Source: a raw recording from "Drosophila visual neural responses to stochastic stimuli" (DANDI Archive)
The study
The authors alter ion channel expression in single cell types of the motion-detection circuit in the optic lobe of living Drosophila, image neurons while the flies view visual stimuli, and ask how the timing of excitatory and inhibitory inputs relates to the speed tuning of motion detection. T4 cells, selective for the direction of moving light edges, receive excitation from Mi1 and Tm3 and inhibition from Mi4 and CT1.

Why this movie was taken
It is one of many Mi1 recordings, made to compare control and manipulated flies. This one is a control female (Mi1_GC6f), no manipulation listed. One grey panel shows GCaMP6f fluorescence in Mi1 neurons (brighter when calcium rises), by two-photon imaging at 930 nm. The clip is an excerpt (raw frames 9051-9830 of 11577), 0 to 59.69 s, 195 frames, 4 raw frames averaged into each (about 0.31 s per frame, taking 13 Hz as the rate; the series header says 3 Hz). Averaging and 1 px smoothing hide fast changes. Contrast is fixed. Stored frames appear already motion-corrected; black margins and jumps can remain, and 21 raw frames were moved back. Stripes or uniform flicker are probably stray stimulus light. The stimulus during the clip is not stored; scale is unknown; the view may be rotated or mirrored. The excerpt was not chosen for its content and may be uneventful.

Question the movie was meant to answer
How does calcium in Mi1 neurons of a control fly change over time during a visual stimulus session?

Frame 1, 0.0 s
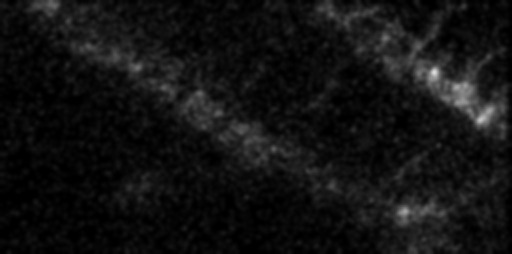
Mi1 neurons are columnar cells of the medulla, one per column, so the population samples visual space point by point. They belong to the ON pathway: from other work, light reduces glutamate release from L1, which relieves inhibition of Mi1, and Mi1 depolarises and excites T4 dendrites in medulla layer M10, probably with acetylcholine. Each Mi1 arborises in layers M1, M5 and M9/10, linked by a thin axon. Here GCaMP6f reports calcium entering these neurites as they depolarise, and the control fly shows how normal Mi1 cells respond, against which channel manipulations can be compared.

The Mi1 arbors of neighbouring columns line up into two roughly parallel bands, as expected of layered terminals, with faint oblique neurites crossing the space between them. One band is stronger and sends fine processes away from the other, perhaps cell-body fibres leaving M1; the longer, dimmer band could then be M5, and the weak patch beyond it part of M9/10, but this view does not prove the assignment.

Calcium looks uneven: a few compact varicosities in the stronger band outshine their neighbours. Some columns may be active, but indicator expression, arbor density and focal depth could also explain this. One frame sets no baseline, and the stimulus is unknown.

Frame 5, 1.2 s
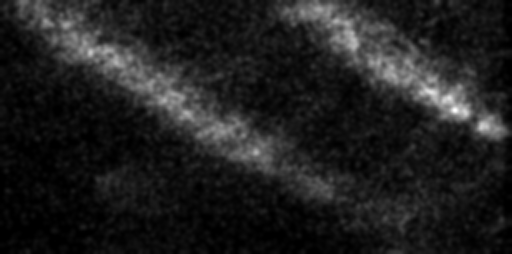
Mi1 neurons across many columns raise their calcium together. Both bands stay dim at 0.3 s, begin to brighten by 0.6 s, and are clearly brighter at 0.9 and 1.2 s, when their signal above background is more than double that at 0.3 s. The longer band lights up along most of its length and the weak deeper patch brightens modestly, while the dark tissue away from the arbors does not follow, so stray stimulus light is an unlikely cause. A widespread brightness increase could have relieved L1's inhibition of many Mi1 cells at once, depolarising them and opening voltage-gated calcium channels in every layer.

Brain movement is superimposed. The fine processes and the oblique neurites change or fade from frame to frame, and a bright terminal cluster at the end of the longer band is lost by 0.3 s, as if the brain shifts in depth and brings different arbors into the plane. Such shifts swap anatomy and would not be expected to lift both layers and all columns together. The compact bright varicosities noted earlier probably reflect focal depth at least as much as selective column activity.

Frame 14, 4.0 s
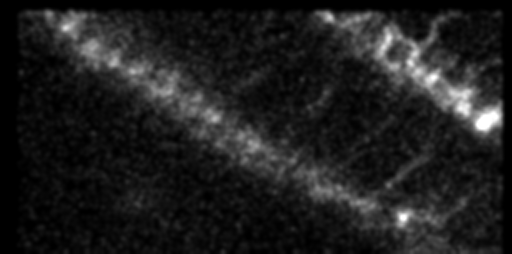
Mi1 neurons hold the calcium they gained by 1.2 s: both layers stay at about two to three times their 0.3 s level above background throughout this interval, whichever arbors are in focus. Sustained depolarisation, with channels kept open against the pumps, would do this; the cells are responding either to maintained light or to repeated brightenings too fast to resolve here.

On top of this plateau, the arbors move in and out of the focal plane. At 1.8 s a loop of neurites around a dark centre, a fine outward process and a very bright terminal appear in the stronger band. They blur or vanish at 3.1 s, when the arbor again looks diffuse as it did at 1.2 s, and return in the same arrangement by 3.7 s. Calcium would change the brightness of these structures, not swap one anatomy for another, so the brain is probably moving in depth, perhaps with muscle contractions or breathing.

The loop is probably an Mi1 arbor wrapping an unlabelled profile, such as another neuron's terminal or a trachea; a cell body with a GCaMP-free nucleus is less likely within a neuropil layer. Thin neurites crossing between the bands fit Mi1 axons linking layers.

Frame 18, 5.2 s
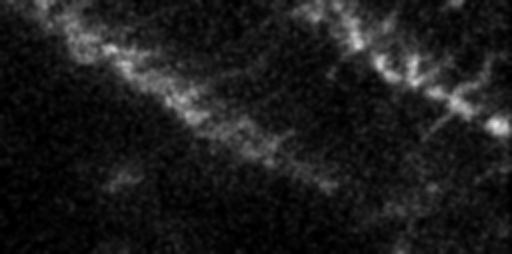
Mi1 neurons still hold raised calcium while the brain carries a different set of neurites into focus. The longer band stays about twice as bright above background as at the start, so the plateau continues. The loop and the bright terminal of the longer band blur by 4.3 s, and the stronger band turns diffuse and dimmer by 4.6 to 4.9 s. By 5.2 s it has sharpened into separate clumps. The far end of the longer band fades while the weak deeper patch becomes clearer; opposite changes with new anatomy fit a tilt or depth shift better than activity.

The new plane is informative about Mi1 structure. One neurite appears to enter the stronger band from outside, thicken into an arbor and continue toward the longer band. This is what a cell-body fibre, M1 arbor and descending axon would look like, strengthening the M1 and M5 assignment, although overlapping neighbours could mimic it. The gaps between clumps probably reflect the columnar spacing of Mi1 arbors, cut in a thin section, rather than silent columns.

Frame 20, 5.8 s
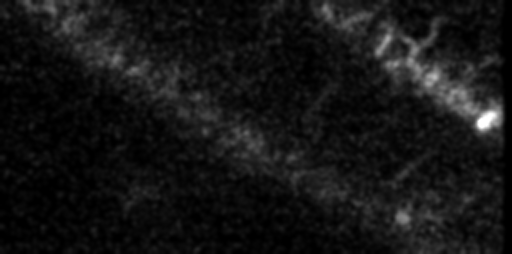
Mi1 neurons lose much of their shared calcium, about 5 s after it rose. The separate clumps of the stronger band merge into a diffuse strip at 5.5 s, and by 5.8 s the loop plane is back, with its forked outward process. That allows a fair comparison with 4.0 s: the loop and process are again resolved, yet the longer band has lost more than half of its signal above background and the arbors around the loop are dimmer too. The weak deeper patch also fades. Repolarisation, perhaps as L1 releases more glutamate after a light decrement, would close calcium channels in each layer while pumps clear calcium, and a fall within about 0.6 s is compatible with GCaMP6f.

One varicosity at the end of the stronger band stays extremely bright. It lies at the edge of the sampled tissue and probably holds dense indicator in sharp focus, though local calcium could contribute.

The outward process meets the loop's wall at the fork, as a cell-body fibre joining its M1 arbor would. Short faint segments between the bands are probably Mi1 axons cut obliquely by the thin optical section.

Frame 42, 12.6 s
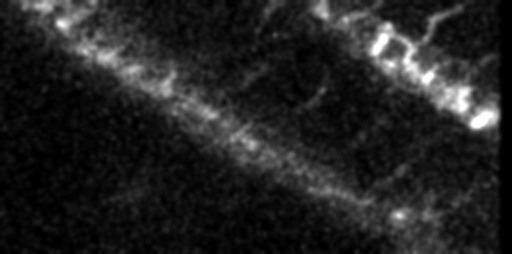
Mi1 neurons spend several seconds at low calcium, then undergo a second strong shared rise. Both layers stay dim from about 6.2 to 10.5 s through many focal planes, including sharp loop views at 8.0 and 10.5 s, so defocus cannot explain the low. Both bands brighten at 10.8 to 11.1 s and stay bright, becoming brightest at 12.6 s, when the longer band is lit along most of its length. In matched loop views, the presumed M5 arbors at 11.1 s are at least half as bright again as at 10.5 s and the M1 arbors about twice as bright.

Depolarisation spreading through each Mi1 cell, perhaps after a light increment relieved L1's inhibition, could raise calcium in both layers and many columns. The loop's outward process also brightens, so calcium may rise in this fibre too, although sharper focus at 12.6 s probably adds to it and to the clearer axon segments. Dark tissue beyond the bands does not brighten, which argues against uniform stray light.

This rise follows the first, at 0.9 s, by about 10 s, with roughly 5 s of high and 5 s of low calcium between them, as a repeating light stimulus would produce.

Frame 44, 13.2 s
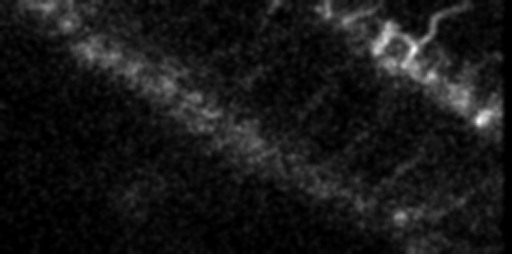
Mi1 neurons probably lose part of the calcium they held at 12.6 s, without returning to the earlier low. The arbors and varicosities of the stronger band dim at 12.9 s and again at 13.2 s, and the longer band loses about 40% of its signal above background, yet both remain brighter than through most of the low before 10.5 s. The loop and its outward process stay sharp, and the process keeps its brightness while the neighbouring arbors fade, which favours calcium leaving the arbors over a simple loss of focus.

A fall within about 0.6 s is compatible with GCaMP6f decay as Mi1 partly repolarises, voltage-gated channels close and pumps clear calcium. A brief dimming within the stimulus, or adaptation after the peak, could drive this, but the stimulus is unknown. A small depth shift is the main alternative: a curved axon segment between the bands nearly disappears, and M1 and M5 arbors a little above or below the plane could be lost while the process stays in it.

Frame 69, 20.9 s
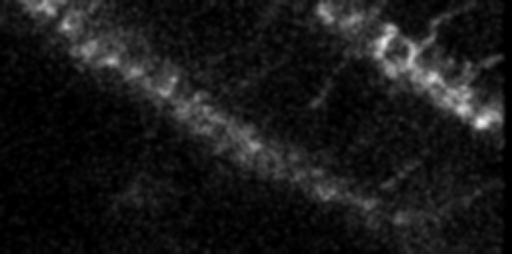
Mi1 neurons complete their second calcium plateau, fall to a low, and begin a third shared rise. Both bands are bright from 13.5 to 14.8 s through junction, diffuse and loop planes, so the dip at 13.2 s did not end the response. By about 15.1 s both layers dim, some 4 to 5 s after the rise began, and they weaken further toward 17.2 s in the recurring loop plane, where the loop is still recognisable. They remain low through the planes at 18.5 and 19.7 s and then brighten together at 20.6 to 20.9 s along much of their length.

Repolarisation and calcium clearance would produce the fall, and renewed depolarisation, perhaps from light reducing L1's glutamate release, the recovery. The new rise comes about 10 s after the one near 10.8 s, the same spacing as before.

The bright varicosity behaves differently, peaking at 17.2 s when its neighbours are dim. Its column may see a different part of the stimulus, but a small depth shift is at least as likely.

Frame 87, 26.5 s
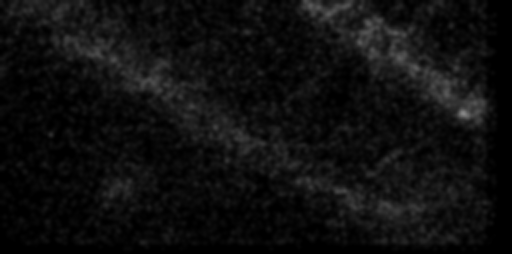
Mi1 neurons hold a third plateau of raised calcium for about 5 s and then lose it sharply. From 20.9 to 25.5 s both layers stay bright on average, with a brief dip near 21.2 s, through loop and junction planes alike. The end is clear in matched loop views: at 25.5 s the loop, its crisp outward process and the longer band are all bright, and by 26.2 s the loop is still resolved but the M1 arbors and the M5 band have each lost about half of their signal. By 26.5 s the arbors are dimmer again as the loop also blurs. Repolarisation, perhaps as L1 resumes glutamate release, followed by calcium clearance would explain a fall this fast and this widespread; a depth shift contributes only to the last step. The outward process dims together with the arbors, so calcium probably falls there too.

This low begins about 10 s after the one near 15 s, so the cycle is repeating.

At 21.8 and 24.6 s the loop gives way to intense varicosities from which a neurite runs toward the longer band. Its repeated appearance supports an Mi1 axon descending from an M1 arbor, probably to M5.

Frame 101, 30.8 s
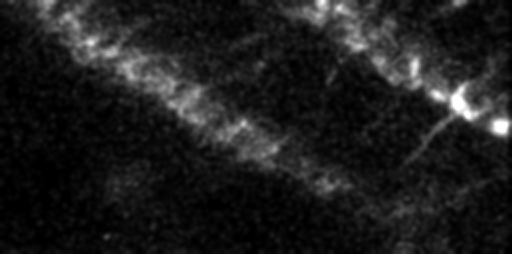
Mi1 neurons spend most of this interval at low calcium, then show a fourth strong shared rise. Both bands stay modest from 27.1 to 30.2 s through several focal planes, brighten at 30.5 s and are intense by 30.8 s. The rise comes about 10 s after the previous one and is as widespread.

The best comparison is between 28.0 and 30.8 s, when similar anatomy is in focus: an outer branch meets the stronger band and a thin neurite descends toward the longer one. By 30.8 s the arbor at this junction and the end varicosity are intense, and the longer band is about two and a half times as bright above background over many columns. The deeper patch gains a little. Sharper focus helps at the junction, but cannot easily explain a rise in both layers.

Depolarisation spreading between layers, perhaps after light reduced L1's glutamate release, would open calcium channels in both arbors. The junction fits a cell-body fibre, M1 arbor and descending axon.

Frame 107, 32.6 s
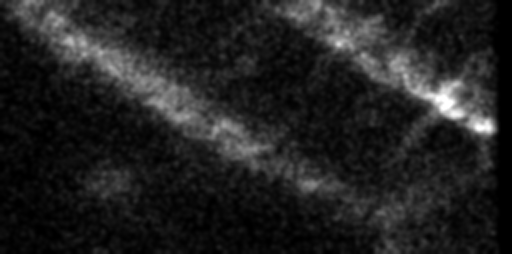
Mi1 neurons keep the calcium gained by 30.8 s, although the brain again moves through several depths. The same arbor junction and descending neurite are sharp at 30.8 and 32.3 s, and between those times the longer band is equally bright and the junction still intense, so the cells remain depolarised. By 32.6 s both layers are at least as bright as at 30.8 s even though the descending neurite blurs, and the deeper patch has strengthened with them.

The dimming at 31.4 to 31.7 s coincides with the loop plane and the return of brightness with a diffuse plane at 32.0 s, so it cannot be read as calcium decay; even then both bands are brighter than in the preceding low.

At 32.3 s the junction's branches also curve around a dark centre, like the earlier loop farther along the layer, suggesting that Mi1 arbors wrap unlabelled profiles in more than one column.

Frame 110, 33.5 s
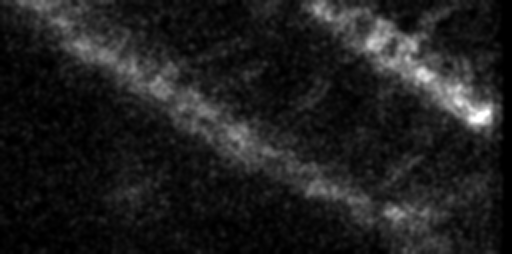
Mi1 neurons hold calcium at its high level while the brain first shifts abruptly and then drifts through nearby depths. Both layers stay as bright as at 32.6 s, whichever plane is in focus, so the plateau that began at 30.5 s continues. The intense arbor junction and its descending neurite give way by 32.9 s to the loop with its crisp outward process. By 33.5 s the process has blurred and the loop's walls have thickened around a smaller dark centre, as expected if the section grazes the edge of an unlabelled profile wrapped by Mi1 branches, although motion within the averaged frame could also fill it in.

The end varicosity and nearby arbors of the stronger band brighten at 33.2 s and then partly dim, while the longer band changes only slightly. Depolarisation shared between layers should move both, so focus is the likelier cause of this small change.

Short neurite segments persist between the bands, one ending near a varicosity in the longer band, which fits Mi1 axons approaching M5 arbors.

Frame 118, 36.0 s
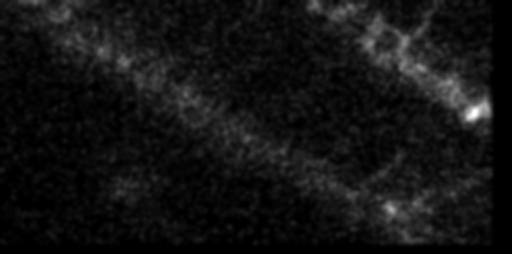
Mi1 neurons end their fourth calcium plateau, about 5 s after it began. In the loop plane at 33.8 and 34.5 s both bands are bright; they decline slowly through a diffuse plane at 34.8 s and the junction plane at 35.1 s, where the longer band is still well above its previous low, and then drop steeply between 35.7 and 36.0 s. At 36.0 s the loop's walls, neighbouring arbors and most of the longer band have lost about half of their signal above background relative to 33.8 s, yet the loop and its outward process are still resolved and a short axon segment persists, so defocus alone is unlikely. The deeper patch dims as well. Repolarisation, perhaps as L1 releases more glutamate, would close calcium channels in each layer while pumps clear calcium. The slow decline before it could be adaptation, or part of the movement.

The end varicosity stays bright at 36.0 s, so it probably holds dense indicator, or its column remains active. A depth or tilt change still contributes, since a second neurite appears near the end of the longer band.

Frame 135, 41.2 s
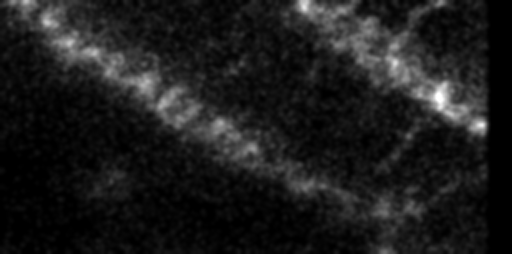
Mi1 neurons stay at low calcium until about 40.3 s, then undergo a fifth strong shared rise, about 10 s after the last. The low is best supported at 37.8 s, when the loop, its outward process and several axon segments between the layers are sharp yet the longer band remains modest. The dimmer, diffuse arbors at 36.9 and 38.8 s add little, because focus is also lost.

Both layers begin to brighten at 40.6 s and are bright by 40.9 to 41.2 s, with the longer band lit over many columns. Between loop views at 40.0 and 40.9 s the M5 arbors gain by more than half, and the outward process brightens too, so calcium may also rise in that fibre. Renewed depolarisation, perhaps as light reduces L1's glutamate release, would open calcium channels in both arbors. The plane also changes by 41.2 s, so the size of the rise there is uncertain.

The longer band now resolves into clumps, probably neighbouring M5 arbors. The deeper patch gains at 40.9 s but fades at 41.2 s; as a weak, probably out-of-focus structure it is a poor guide to single frames.

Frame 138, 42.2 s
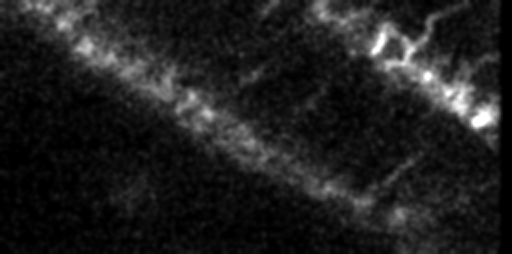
Mi1 neurons keep the calcium gained by 41.2 s, at about twice the preceding low, and movement of the brain explains most of the changes within this interval. Both bands dim at 41.5 s as their fine neurites blur, so that drop cannot be read as calcium clearance. The loop returns with thick, hazy walls at 41.8 s and sharpens by 42.2 s, when its outward process and the short axon segments between the layers also become crisp. The stronger band becomes intense then, while the longer band gains only modestly. Depolarisation shared between M1 and M5 arbors should raise both, so focus probably dominates, perhaps with a small calcium rise added.

The sharp view shows the outward process joining a branch point on the loop's wall, as a cell-body fibre entering its M1 arbor would. The change from thick to thin walls supports Mi1 branches wrapping an unlabelled profile, seen first grazed or blurred and then cut cleanly. One axon segment now reaches almost to the longer band, consistent with an axon arriving at its M5 arbor.

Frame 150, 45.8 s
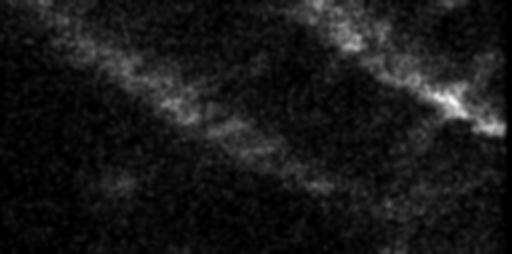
Mi1 neurons hold raised calcium until about 45.5 s and begin to lose it by 45.8 s, closing a fifth plateau of about 5 s. Within the plateau both layers dip modestly at 43.4 to 44.0 s, when the arbors are diffuse, but remain well above the low before 40.3 s. The loop plane gives the fairest comparison: at 44.6 s the loop and its outward process are well resolved and the M1 arbors and presumed M5 band are somewhat dimmer than at 42.2 s, and by 45.2 s varicosities in both layers are as bright again while the process gains much less. A partial fall and recovery of calcium, as a fluctuating stimulus could cause, or a small depth shift would explain this.

By 45.8 s brain movement replaces the loop with the arbor junction and a faint descending neurite. The same junction view at 43.1 s had a clearly brighter M5 band, so the dimming at 45.8 s is probably the start of calcium clearance as the cells repolarise, perhaps because L1 resumes glutamate release. The junction itself remains bright and may lag, or may simply hold dense arbor.

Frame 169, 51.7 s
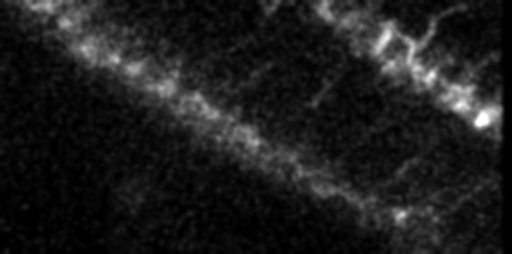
Mi1 neurons go through another low-calcium phase and then a sixth strong shared rise. Both layers are dim by 46.8 s, when the loop and end varicosity are still recognisable, and stay low through loop, junction and diffuse planes until 50.5 s; at 49.8 s the loop is resolved and the presumed M5 band is still weak.

Two planes support the rise. The junction plane shows a brighter M5 band at 50.8 s than at 49.2 s, and the loop plane shows brighter arbors in both layers at 51.7 s than at 49.8 s. The outward process and axon segments also brighten by 51.7 s, so either sharper focus contributes or calcium rises there too.

The rises near 0.9, 10.8, 20.6, 30.5, 40.7 and 50.8 s are spaced by very nearly 10 s, each followed by roughly 5 s of high and 5 s of low calcium. Brain movement is faster and irregular and does not share this rhythm. A light stimulus repeating every 10 s and acting through L1 is therefore the likeliest cause, though unproven without its record.

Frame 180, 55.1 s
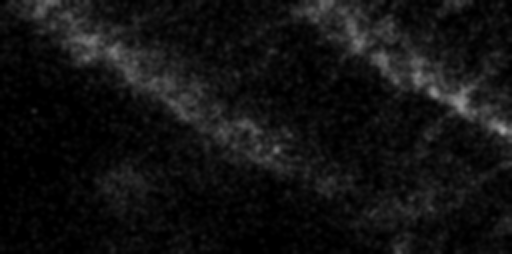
Mi1 neurons hold the calcium gained by 51.7 s until about 53.2 s and then lose it, and the fall is well supported because it appears in three recurring planes. In the diffuse plane, both layers are dimmer at 53.5 s than at 52.3 s. In the loop plane, the M1 arbors, end varicosity and presumed M5 band are weaker at 54.5 s than at 51.7 s, though the loop is still resolved. The arbor junction is intense at 52.9 s but much fainter by 55.1 s, beside a dimmer M5 band. Blur contributes there, since the descending neurite almost disappears.

Repolarisation, perhaps as L1 releases more glutamate, would close calcium channels while pumps clear calcium. The decline is uneven, with a partial recovery at 53.8 s, and starts 1 to 2 s earlier in the cycle than most previous falls, which could reflect adaptation, a varying stimulus or movement.

The junction's large drop shows that its brightness depends on calcium as well as on dense arbor. The deeper patch also dims between the two junction views, as M9/10 arbor of the same cells would.

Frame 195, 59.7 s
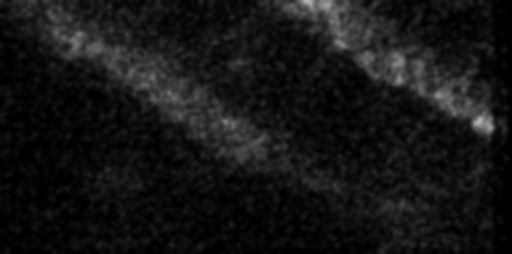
Mi1 neurons return to low calcium and stay there for almost all of this interval. Both layers brighten briefly at 55.7 s, a last flicker of the preceding response or a passing plane, and then remain dim from about 56.0 s. In the loop plane at 56.6 s the outward process and axon segments are sharp, yet the presumed M5 band is weak, so defocus does not explain the low.

At 58.2 s the loop's walls, the end varicosity and the M5 band brighten while the fine neurites blur or vanish, but this lasts only one averaged frame, about 0.3 s, and both bands are dim again by 58.5 s. A passing depth shift that thickens the arbors is a likelier cause than a calcium rise; a small transient in the cells cannot be excluded.

By 59.1 s the brain has moved toward the junction plane, where a descending neurite reappears but the junction stays much dimmer than at 52.9 s. The diffuse arbors brighten slightly at 59.4 s and fade again at 59.7 s. With the last shared rise at 50.8 s, this long low fits the 10 s cycle, and the recording ends before the next rise would be due.

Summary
Mi1 neurons carry ON signals through the medulla, one cell per column. From other work, light reduces L1's glutamate release, Mi1 depolarises, calcium enters its arbors, and Mi1 excites T4; both the glutamate-gated channel GluClα and the GABA receptor Rdl shape this ON response [PMC6845231]. Here GCaMP6f marks two layers of Mi1 arbors, probably M1 and M5, crossed by thin axon segments.

Calcium in both layers and across the columns in view rose and fell together six times, close to every 10 s. Rises came near 0.9, 10.8, 20.6, 30.5, 40.7 and 50.8 s. Each was followed by a plateau of about 4 to 5 s at nearly twice the low signal above background, then a fall near 5.8, 15.1, 25.8, 36.0 and 45.8 s, and between 53.5 and 55 s in the last cycle. Rises would fit depolarisation opening calcium channels, and falls repolarisation and calcium clearance. The brain also moved in depth, bringing a loop of neurites, an arbor junction or diffuse arbor into focus within a second or two; this caused much of the frame-to-frame change but did not follow the 10 s cycle. The clip ends in a low phase.

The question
The movie answers this well in outline. Mi1 calcium alternated between high and low states about 5 s long, with similar size in every cycle and no steady trend. The difference is as large within the loop plane or the junction plane alone as in all frames together, and tissue away from the arbors did not follow it, so neither movement nor stray light explains it. A stimulus repeating every 10 s is the likeliest cause: recordings from three other flies in this dataset, one a control, show about the same period, though two others do not show it clearly. The stimulus record is missing, so the light pattern and the response delay remain unknown, and averaging hides fast changes. Smaller changes within a plateau or a low, such as those near 13.2, 43.7 and 58.2 s, may be movement.

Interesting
1. Calcium stayed high through each 5 s phase, declining only slightly. In other work, Mi1 answers a steady 5 s full-field flash with a peak that decays to a plateau within 2 s [PMC6845231]. The stimulus here may therefore have flickered during each high phase, renewing the ON response, or depth movement may have hidden the peak. Confidence is low to moderate. The stimulus log, or steady and flickering light shown to the same cells, would decide.

2. Mi1 branches encircle a dark profile in the recurring loop plane (12.6, 42.2 s), and perhaps another at the junction (32.3 s). They may wrap another neuron's terminal, glia or a trachea. The loop is certain, its contents unknown. Labelling L1, glia and tracheae, or checking the connectome, would identify them.

3. The weak deeper patch followed the same cycle, by about 1.6-fold, as well as changing with focal plane, so it is probably out-of-focus M9/10 arbor of the same cells rather than unresponsive tissue. The loop's outward process, perhaps a cell-body fibre, also rose about 1.8-fold on average, as much as the arbors, so calcium signals may not be confined to the synaptic layers. Confidence is moderate. A neuropil counterstain, a depth stack and a calcium-insensitive red label during known flashes would test both.

